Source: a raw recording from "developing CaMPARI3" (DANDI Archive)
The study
CaMPARI is a fluorescent calcium sensor that violet light converts permanently from green to red while calcium is high. Its fluorescence also dims reversibly on binding calcium, opposite in sign to GCaMP. To develop CaMPARI3, CaMPARI1 and candidate variants were expressed in mice with viral vectors and compared by two-photon imaging of living visual cortex.

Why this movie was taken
It is one of many recordings made to compare variants; here variant 15, delivered by retro-orbital PHP.N-capsid virus, imaged at 950 nm, 110 µm deep, during visual stimulation (type and timing not stored). Left: fluorescence (darker when calcium rises). Right: same area, fall below each pixel's 85th percentile in the clip, in noise units (1 black, 14 white), so dimming is white. The 150 frames, 0.4 s apart (12 raw frames averaged each), span 0 to 59.6 s and are the last part of a 9640-frame recording. Crop 172x172 of 512x512 px, placed using the authors' traces to include their clearest local dip, so not a random sample. Smoothed in time and space, more on the right. No motion or bleaching correction; noise mottle, tissue movement, bleaching, stray light or vessel shadows can also appear. Scale unknown; orientation may be rotated or mirrored.

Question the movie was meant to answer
Does the sensor's fluorescence change over this minute, and if so where, when and for how long?

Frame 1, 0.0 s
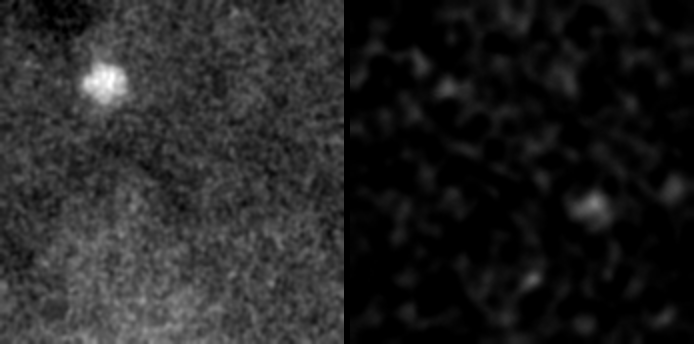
The tissue is upper visual cortex of a living mouse, 110 µm down, around the border of layers 1 and 2/3, where sparse cell bodies sit in neuropil, a felt of dendrites, axons and glial processes. A systemically injected virus has delivered CaMPARI variant 15. When a neuron fires, voltage-gated channels admit calcium, which binds the sensor's calmodulin domain and reversibly dims its green form; buffers and pumps then clear the calcium and fluorescence recovers. Violet light would be needed for permanent conversion, so this clip probes only the reversible dimming, during visual stimulation of unknown timing.

At the start, one compact, probably somatic structure far outshines its surroundings. That means abundant sensor, low calcium or both; brightness alone cannot separate them, and autofluorescence is possible. The clip opens with the tissue already somewhat dimmed: nearly half of the neuropil lies measurably below its own upper baseline, and the bright body carries a modest deficit of about a tenth of its light. A shared calcium rise may therefore be under way, although the first smoothed frame is also noisier. The strongest deficit is a roughly soma-sized patch in neuropil well away from the bright body, where no distinct cell stands out. It could be a weakly labelled cell with raised calcium, but one frame cannot exclude noise. The darkest corner may be a vessel or its shadow.

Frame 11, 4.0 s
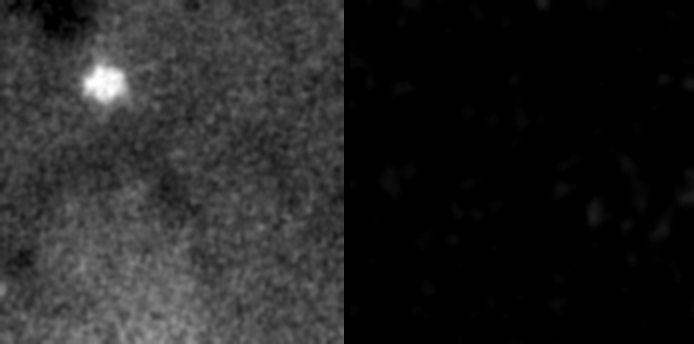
The tissue recovers together to its low-calcium, bright baseline, as expected if calcium left from activity before the clip is cleared and the sensor's calmodulin domain releases it. About half of the neuropil's deficit goes within the first 1.2 s; the rest lingers until about 3.2 s and then disappears by 4.0 s. The bright body holds its modest deficit for over a second, brightens slowly, and makes its largest step over the same last second. Because body and neuropil finish together, the opening dimming was shared, and the noisier start of the smoothed clip cannot explain it.

The soma-sized neuropil patch flagged at the start loses much of its deficit within about 1.2 s, then regains a little and persists in the same place to 3.6 s before fading. Its fixed position over several seconds makes pure noise unlikely. It may be a weakly labelled cell or a dense knot of processes whose calcium clears more slowly than its surroundings. No new dimming begins.

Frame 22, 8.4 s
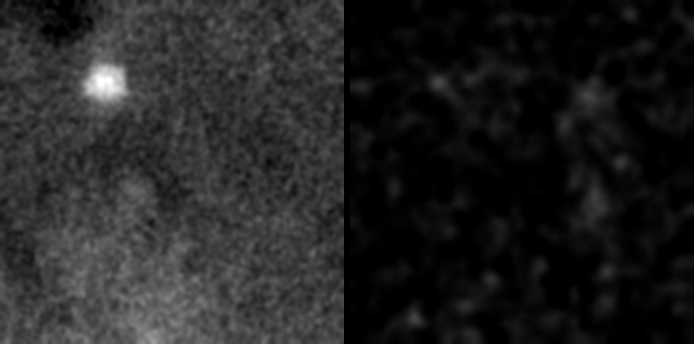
The tissue is at its bright, low-calcium baseline from about 4.4 to 6.4 s, then dims across the whole field. The fall is steepest at 7.6 to 8.4 s, by which time neuropil and bright body have both lost roughly a seventh of their light. Two broad patches on the far side of the neuropil from the body dim most, one of them where the opening patch faded at 4.0 s, so that site has probably dimmed twice.

Shared calcium entry into axons and dendrites, from visual drive or arousal, could dim neuropil together like this. The body's loss matches the neuropil's in proportion and almost in time, so it need not mean a response of its own; light from overlying neuropil or a shared optical change would look the same. A focus shift alone fits poorly, because the body keeps its width and the tissue barely moves sideways. Vessel dilation, which absorbs more light, remains possible. No single cell's response is convincing yet.

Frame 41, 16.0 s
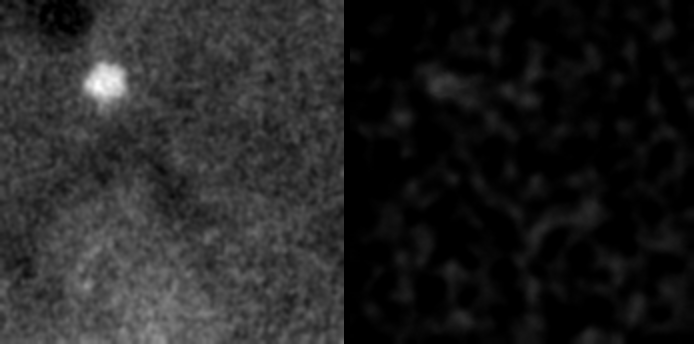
The shared dimming lasts about 5 s rather than fading at once, as expected if calcium keeps entering neuropil for several seconds before clearance wins. The neuropil regains about a third of its loss by 9.6 s, stays at that level until 11.6 s, and is back near its bright baseline by 13 s. The bright body holds its modest deficit to about 11.6 s, still shows much of it at 12.8 s, and recovers by 14.0 s, roughly a second after the neuropil. If the body is a neuron, its small surface relative to its volume would slow clearance from the soma, which could explain that lag.

The field is bright and quiet at 14.0 to 14.8 s. From 15.2 s neuropil and body start to dim together again, and by 16.0 s the neuropil has lost almost as much as at 8.4 s. The onset is about 8 s after the previous one. Movement is a weak explanation for either episode, since the body keeps its size and place. No response specific to the body is established.

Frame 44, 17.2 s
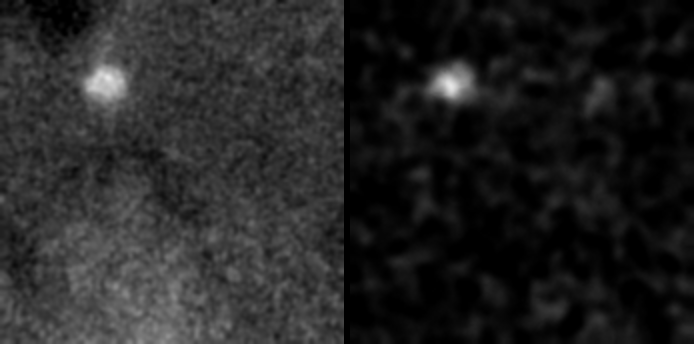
The bright body now dims well beyond a strong shared dimming, the best candidate so far for a single-cell calcium rise. The neuropil keeps dimming to its deepest point yet at 16.8 s, when about two thirds of it is measurably below baseline, and barely eases by 17.2 s. The body matches it in proportion at 16.0 s, then pulls away, and by 17.2 s has lost about a quarter of its light, filling most of the body rather than one edge. If it is a neuron, repeated spikes could be admitting calcium faster than pumps and buffers remove it, so more sensor enters its dim, calcium-bound state; the smoothing makes the true onset uncertain.

Movement explains this poorly, because the body stays in place and does not widen as blurring would make it do. The order, shared dimming first and the body's extra dimming about a second later, would suit a cell driven by the same input as the neuropil. A weaker compact patch emerges in distant neuropil at 16.8 to 17.2 s and needs to persist.

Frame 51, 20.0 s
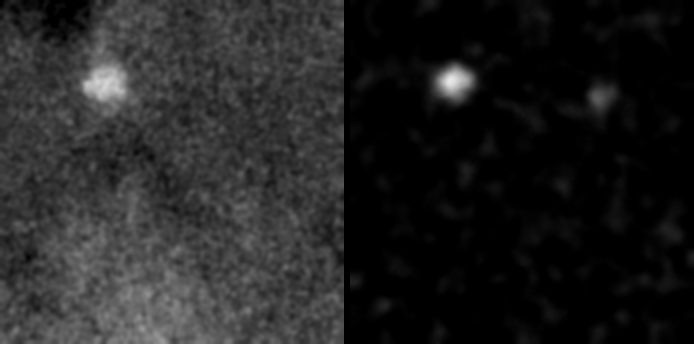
The bright body's dimming deepens, levels off and then begins to reverse, as expected if a neuron's calcium rose over a few seconds and clearance started to win. The body has lost nearly a third of its light at 19.2 s, with most of the fall complete by 18.0 s, and is clearly brightening by 20.0 s. Such a slow rise suggests repeated spiking rather than a single spike, though slow sensor kinetics and smoothing could also stretch it.

The neuropil remains dimmed through this time. It eases slightly near 18.0 s, dips again at 18.8 to 19.2 s and then recovers with the body, so both appear to follow one input lasting about 4 s. The weaker patch in distant neuropil becomes compact and is strongest at 19.2 s, together with the body, and dims well beyond its surroundings, so noise is now unlikely. It may be a dim cell sharing input with the bright one, although no distinct soma stands out there.

The body keeps its width and position while dimmed. Blurring strong enough to take a third of its light should widen it visibly, so defocus does not explain the event.

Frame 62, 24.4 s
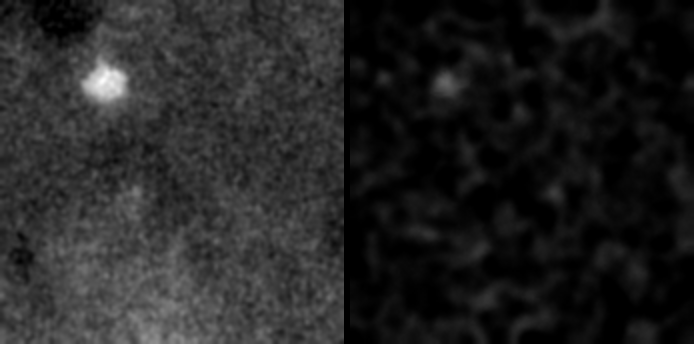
The bright body completes its recovery, as expected if a neuron stops spiking and its pumps and buffers clear the calcium. Its deficit falls steadily from 20.0 s and is small by 21.6 to 22.4 s, so the whole episode lasted about 6 s. The neuropil is already back at baseline by 20.8 s, about a second earlier. The compact patch in distant neuropil recovers alongside the body, which fits two cells sharing input.

The field then stays near its bright, low-calcium baseline until 22.8 s. From 23.2 to 23.6 s the neuropil dims again and by 24.4 s it has lost as much as in either earlier shared episode. The body dims with it by a similar fraction, with nothing extra so far. The probable vascular band below the body loses contrast at 24.0 to 24.8 s, so a small focus shift may add to this episode, but the body does not widen.

The neuropil has now fallen most steeply near 7.6, 15.6 and 23.6 s, with alike depth each time. That regular 8 s spacing suggests repeated visual drive, with only the middle episode recruiting the body strongly.

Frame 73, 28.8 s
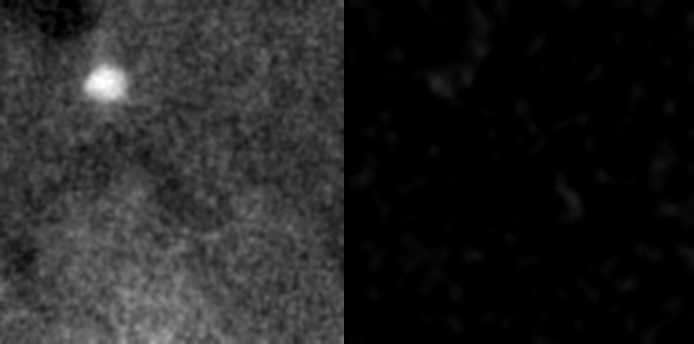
The tissue drifts back to its bright, low-calcium baseline, and the bright body develops no strong response of its own. The shared neuropil deficit is deepest at 24.4 to 24.8 s, halves by about 26.4 s and then fades slowly, with traces until 28.4 s. The body's modest deficit peaks at 25.2 s at about half the depth of the 19 s event, only slightly deeper in proportion than the neuropil's, then weakens into fragments that linger to 28.8 s. If the body is a neuron, slower somatic clearance could explain that lag, also seen after the 8.4 s dimming.

The probable vascular band regains its contrast by 25.6 s, while the neuropil still takes two to three seconds to recover. A focus shift therefore cannot account for most of this episode, and calcium clearing gradually from many processes fits its time course better. A faint curved streak in distant neuropil appears only at 28.8 s and could be noise or a process.

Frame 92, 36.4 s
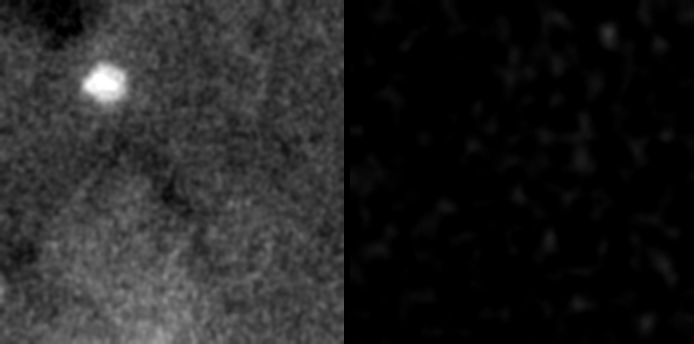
The neuropil goes through another shared dimming and recovery, and the bright body follows it without adding a response of its own. The tissue is at its quietest at 30.0 to 31.2 s, and the curved streak from 28.8 s has gone, so it was probably noise. The neuropil begins to dim at about 31.6 s, is lowest at 33.6 s, thins by 35.2 s and is mostly recovered at 36.4 s. The body loses about the same fraction, roughly a seventh, with its low point also at 33.6 s, unlike its strong event at 19 s.

Dimming has now begun four times, about 8 s apart, which strengthens the case for a rhythm. Repeated visual drive admitting calcium into axons and dendrites could set it, but so could slow vessel-diameter oscillations, known in cortex near 0.1 Hz, by changing light absorption. A simple focus shift explains this episode poorly, since the body keeps its width throughout. The soma-sized patch seen at the very start dims again in the same place at 32.0 to 33.6 s, so it is probably a real, weakly labelled structure. Another compact patch at 34.0 to 35.2 s is too weak to call a cell.

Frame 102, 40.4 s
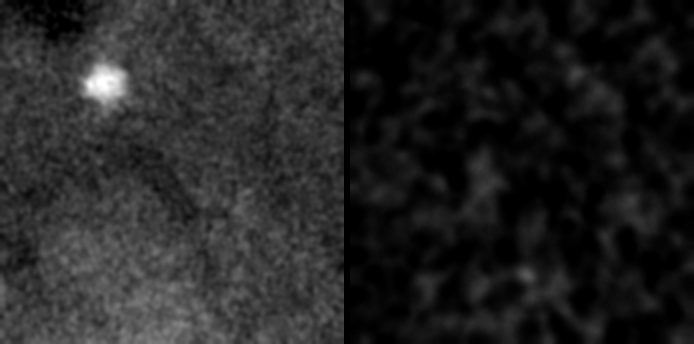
The neuropil rests at its bright, low-calcium baseline for about 3 s, then begins a fifth shared dimming, faint at 39.6 s and clear across much of the field by 40.4 s. The falls are steepest near 7.6, 15.6, 23.6, 31.6 and 39.6 s, so a rhythm of 8 s is hard to dismiss as chance. Repeated visual drive is a good candidate: synaptic input and spikes would admit calcium into many axons and dendrites together. The change from faint to clear within about a second suits calcium better than slow vessel dilation, though stimulus-linked blood flow could share the timing. Stray light is unlikely, because the dimming scales with tissue brightness and nearly spares the dark corner.

The probable vascular band stays visible and the bright body keeps its irregular outline as the dimming begins, so a focus shift again explains little. The body loses some brightness, but its deficit does not stand out from the neuropil's. If it is a neuron, its strong event at 19 s was not a response repeated each cycle. The small distant peak at 40.4 s needs to persist.

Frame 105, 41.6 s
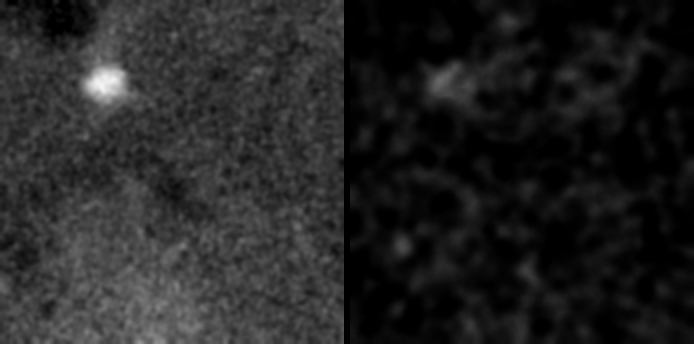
The shared neuropil dimming persists while the bright body's deficit grows past it. The neuropil is at its lowest of the clip so far at 40.8 s, with over two thirds of it below baseline, and has barely eased by 41.6 s. The body, which had been dimming in step with it, keeps falling and from 41.6 s begins to exceed it; its deficit covers much of the body, strongest on one side, and is still about half that of the 19 s event. If the body is a neuron, shared input could have reached its neuropil first, with somatic calcium building up later; it also lagged in the earlier cycles.

Movement explains little of this, since the body's width and position are almost unchanged and the tissue shifts by only a small fraction of the body's width. The uneven deficit across the body may be noise or a calcium rise that is not yet uniform. The small distant peak from 40.4 s weakens, so it is not a convincing cell.

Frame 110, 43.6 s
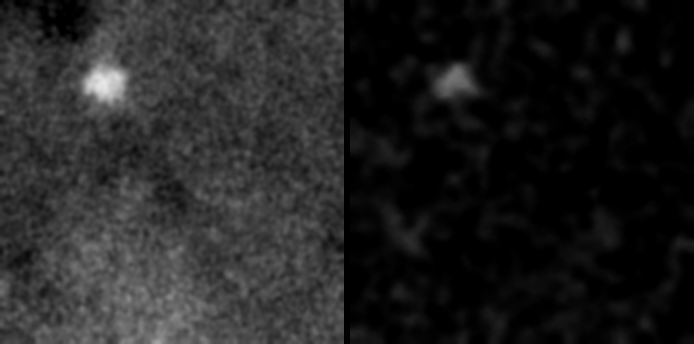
The bright body reaches a second dimming deeper than the tissue around it, as expected if a neuron's spiking raised its somatic calcium and clearance then began. Its deficit fills most of the body by 42.4 s, is deepest at 42.4 to 42.8 s with over a fifth of its light lost, and starts to ease by 43.6 s. That is about two thirds of the 19 s event. The neuropil is recovering but still clearly dimmed, at roughly half its greatest loss by 43.6 s, so the body peaks about two seconds after it. Calcium building up in the soma after shared synaptic input would explain this order.

The two strong events peak about 24 s apart, three of the 8 s cycles. A cell tuned to one stimulus in a repeating set could do that, but two events cannot show it.

The deficit becomes wedge-shaped as one edge recovers first, but the body neither widens nor moves measurably, so movement can contribute little. A small patch at 42.0 to 42.8 s lies at the probable vascular band, so it is not a convincing responding cell.

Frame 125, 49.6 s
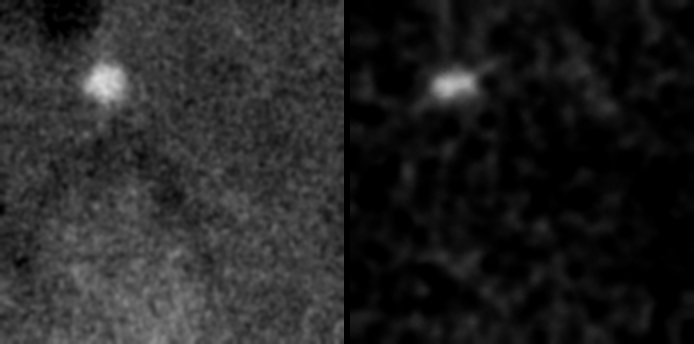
The bright body recovers only partly and then dims strongly again as a sixth shared neuropil dimming arrives. If it is a neuron, pumps and buffers first cleared much of its calcium: its deficit shrinks by more than half by 44.8 s, then stalls at a modest level until about 47.2 s. The neuropil has meanwhile come back close to its bright baseline, so some calcium, or slowly recovering sensor, may remain in the body. The neuropil starts to dim at 47.6 s and over half of it is below baseline by 48.4 to 48.8 s. By 48.8 s the body is already falling faster than the neuropil, and by 49.6 s its deficit is well beyond it, which suggests spiking adding somatic calcium to shared input.

The onset extends the 8 s rhythm. This strong event comes one cycle after the last, so a simple three-cycle spacing does not hold; variable responses, or responses to more than one stimulus in a set, fit better.

Faint deficits extend obliquely from both sides of the body at 49.6 s. They could be dendrites sharing the calcium rise, but they are near the noise. The body looks slightly smaller rather than broader, which does not suggest defocus.

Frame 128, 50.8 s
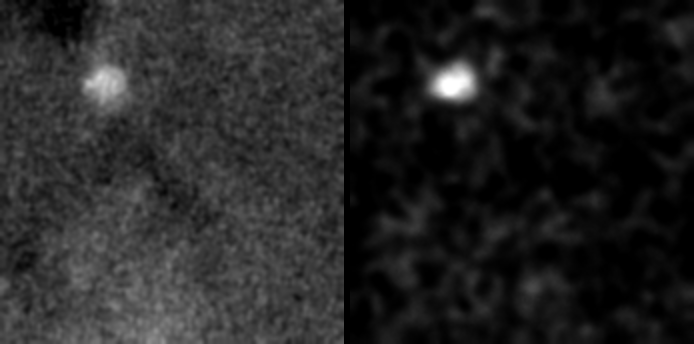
The bright body's dimming nears its maximum while the neuropil stays dimmed, as expected if a neuron keeps spiking during an input that still drives the tissue around it. The body's deficit climbs quickly to 50.4 s, where the core reaches the top of the display scale, and gains little more by 50.8 s, suggesting that calcium entry and clearance are nearing balance. By then the body has lost nearly a third of its light, as much as in the 19 s event, against about a seventh for the neuropil. The neuropil deepens slightly too, reaching this cycle's low point at 50.8 s with over 60% of it below baseline. The calcium rise is therefore shared, but strongest in this cell.

The deficit changes from a band to filling most of the body, and the body keeps its width as it dims, so defocus does not explain it.

The oblique extensions from 49.6 s fade while the body's deficit grows. Dendrites sharing the rise should probably have persisted, so they were more likely noise.

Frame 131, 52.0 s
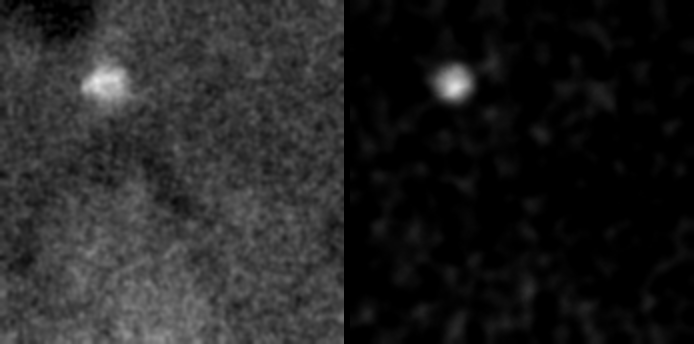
The bright body passes its peak and begins to recover, as expected if a neuron's spiking slows and pumps and buffers now remove calcium faster than it enters. Its deficit is deepest and level at 50.8 to 51.2 s, eases by 51.6 s and drops clearly by 52.0 s, though it is still strong. The body itself brightens over the same interval, so sensor is probably releasing calcium; bleaching could not reverse this way.

The neuropil turns at the same time but recovers faster: by 52.0 s it has regained about half its loss, against about a quarter for the body. Their common turning point suggests that one input ended for both, near 51 s. The body's slower return fits slower somatic clearance, or spiking that outlasted the input. The body and neuropil also began recovering close together after the 19 s event.

The remaining deficit is a compact disc covering the body rather than one edge, and the probable vascular band stays clear throughout. Both favor calcium over defocus.

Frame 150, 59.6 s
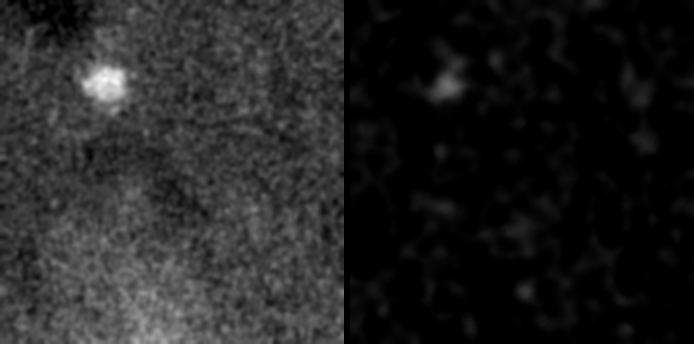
The bright body recovers most of the way, then joins a seventh shared dimming. If it is a neuron, spiking has probably slowed enough for pumps and buffers to clear much of its calcium: its deficit is halved by 53.2 s and small by 54.8 to 55.2 s, although it does not regain its earlier brightest level.

The neuropil dims again from 55.6 s, is lowest at 56.4 s, as deep as in most earlier cycles, and is more than half recovered by 58.8 s. The body loses a similar fraction, with its low point near 57.4 s, and outlasts the neuropil to the end, as in earlier cycles. Its deficit is fragmented, and nothing shows an added response. The scattered 59.6 s deficits may partly be end-of-clip noise.

Over the minute, fluorescence therefore changes reversibly: in the neuropil every 8 s with similar depth, and far more strongly in one body after only three of those onsets. Repeated visual drive reaching the whole field, with a selective or variable cell, is the likeliest reading. Stimulus times are not stored, and stimulus-linked blood flow could add to the shared part, so it remains unproven.

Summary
Neurons admit calcium when they spike. CaMPARI's calmodulin domain binds it and the green form dims, then fluorescence recovers as pumps and buffers clear the calcium. In this clip, sparsely labelled visual cortex alternated between a bright, low-calcium baseline and shared dimming.

The neuropil was already dimmed at the start and recovered by about 4 s. It then dimmed seven more times, falling most steeply near 7.6, 15.6, 23.6, 31.6, 39.6, 47.6 and 55.6 s. Each fall took roughly 10 to 15% of the light above the dark corner's level.

One bright, probably somatic body joined every dimming by a similar fraction, but went much further after three onsets: about 31% down at 19.2 s, 22% at 42.8 s and 32% near 51 s. It usually recovered about a second or more after the neuropil.

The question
Yes, fluorescence changes, and the movie shows where, when and for how long; it answers only partly because the cause is unproven. The body's three strong events ran from about 16 to 22 s, 40 to 45 s and 48 to 55 s, including their tails. The neuropil's dimmings are shallow, cover the field and last about 3 to 5 s at half depth. Brightening after each event rules out bleaching.

Calcium is the likeliest cause of the body's strong events. The body shifts by less than a thirtieth of its width and does not widen, whereas blurring enough to dim it as much should widen it by over a tenth. The shared part is less certain: vessel dilation can dim even calcium-insensitive GFP during grating stimuli under two-photon imaging of mouse visual cortex (PMC12119086). The crop was chosen for its clearest dip, so these events do not show how typical such responses are.

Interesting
1. The 8 s rhythm is probably the visual stimulus. Another recording from this mouse, deeper in cortex, shows the same period and almost the same phase counted from its own start, which free-running vessel oscillation should not produce; single clips from other mice show no such rhythm. Related sensor studies used 4 s of blank and 4 s of drifting grating, 40 trials in 320 s (PMC4846379), close to this recording's 321 s at 30 frames per second. A CaMPARI study also used 4 s gratings with 4 or 8 s of gray (PMC9871923). I am confident of the rhythm, fairly confident of its cause. Logged stimulus times and a calcium-insensitive red protein would separate calcium from blood flow.

2. The neuropil responded every cycle, the body strongly in only three of seven. In mouse visual cortex neuropil responses to gratings are known to be more reliable than those of nearby cells (PMC5519560). The two strongest events are four cycles apart, which would be opposite directions of one orientation if eight directions ran in order; the 42.8 s event would be a neighbouring direction. That order is a guess. Repeats of each direction over the full recording would test it.

3. A compact patch in distant neuropil dimmed with the body near 19 s, well beyond its surroundings. At other times it barely exceeded the shared dimming. Another patch dimmed at the start and again near 32 s. Either could be a weakly labelled cell or dense processes; my confidence is low. A z-stack with a nuclear marker, then trial-by-trial correlation, would test this.

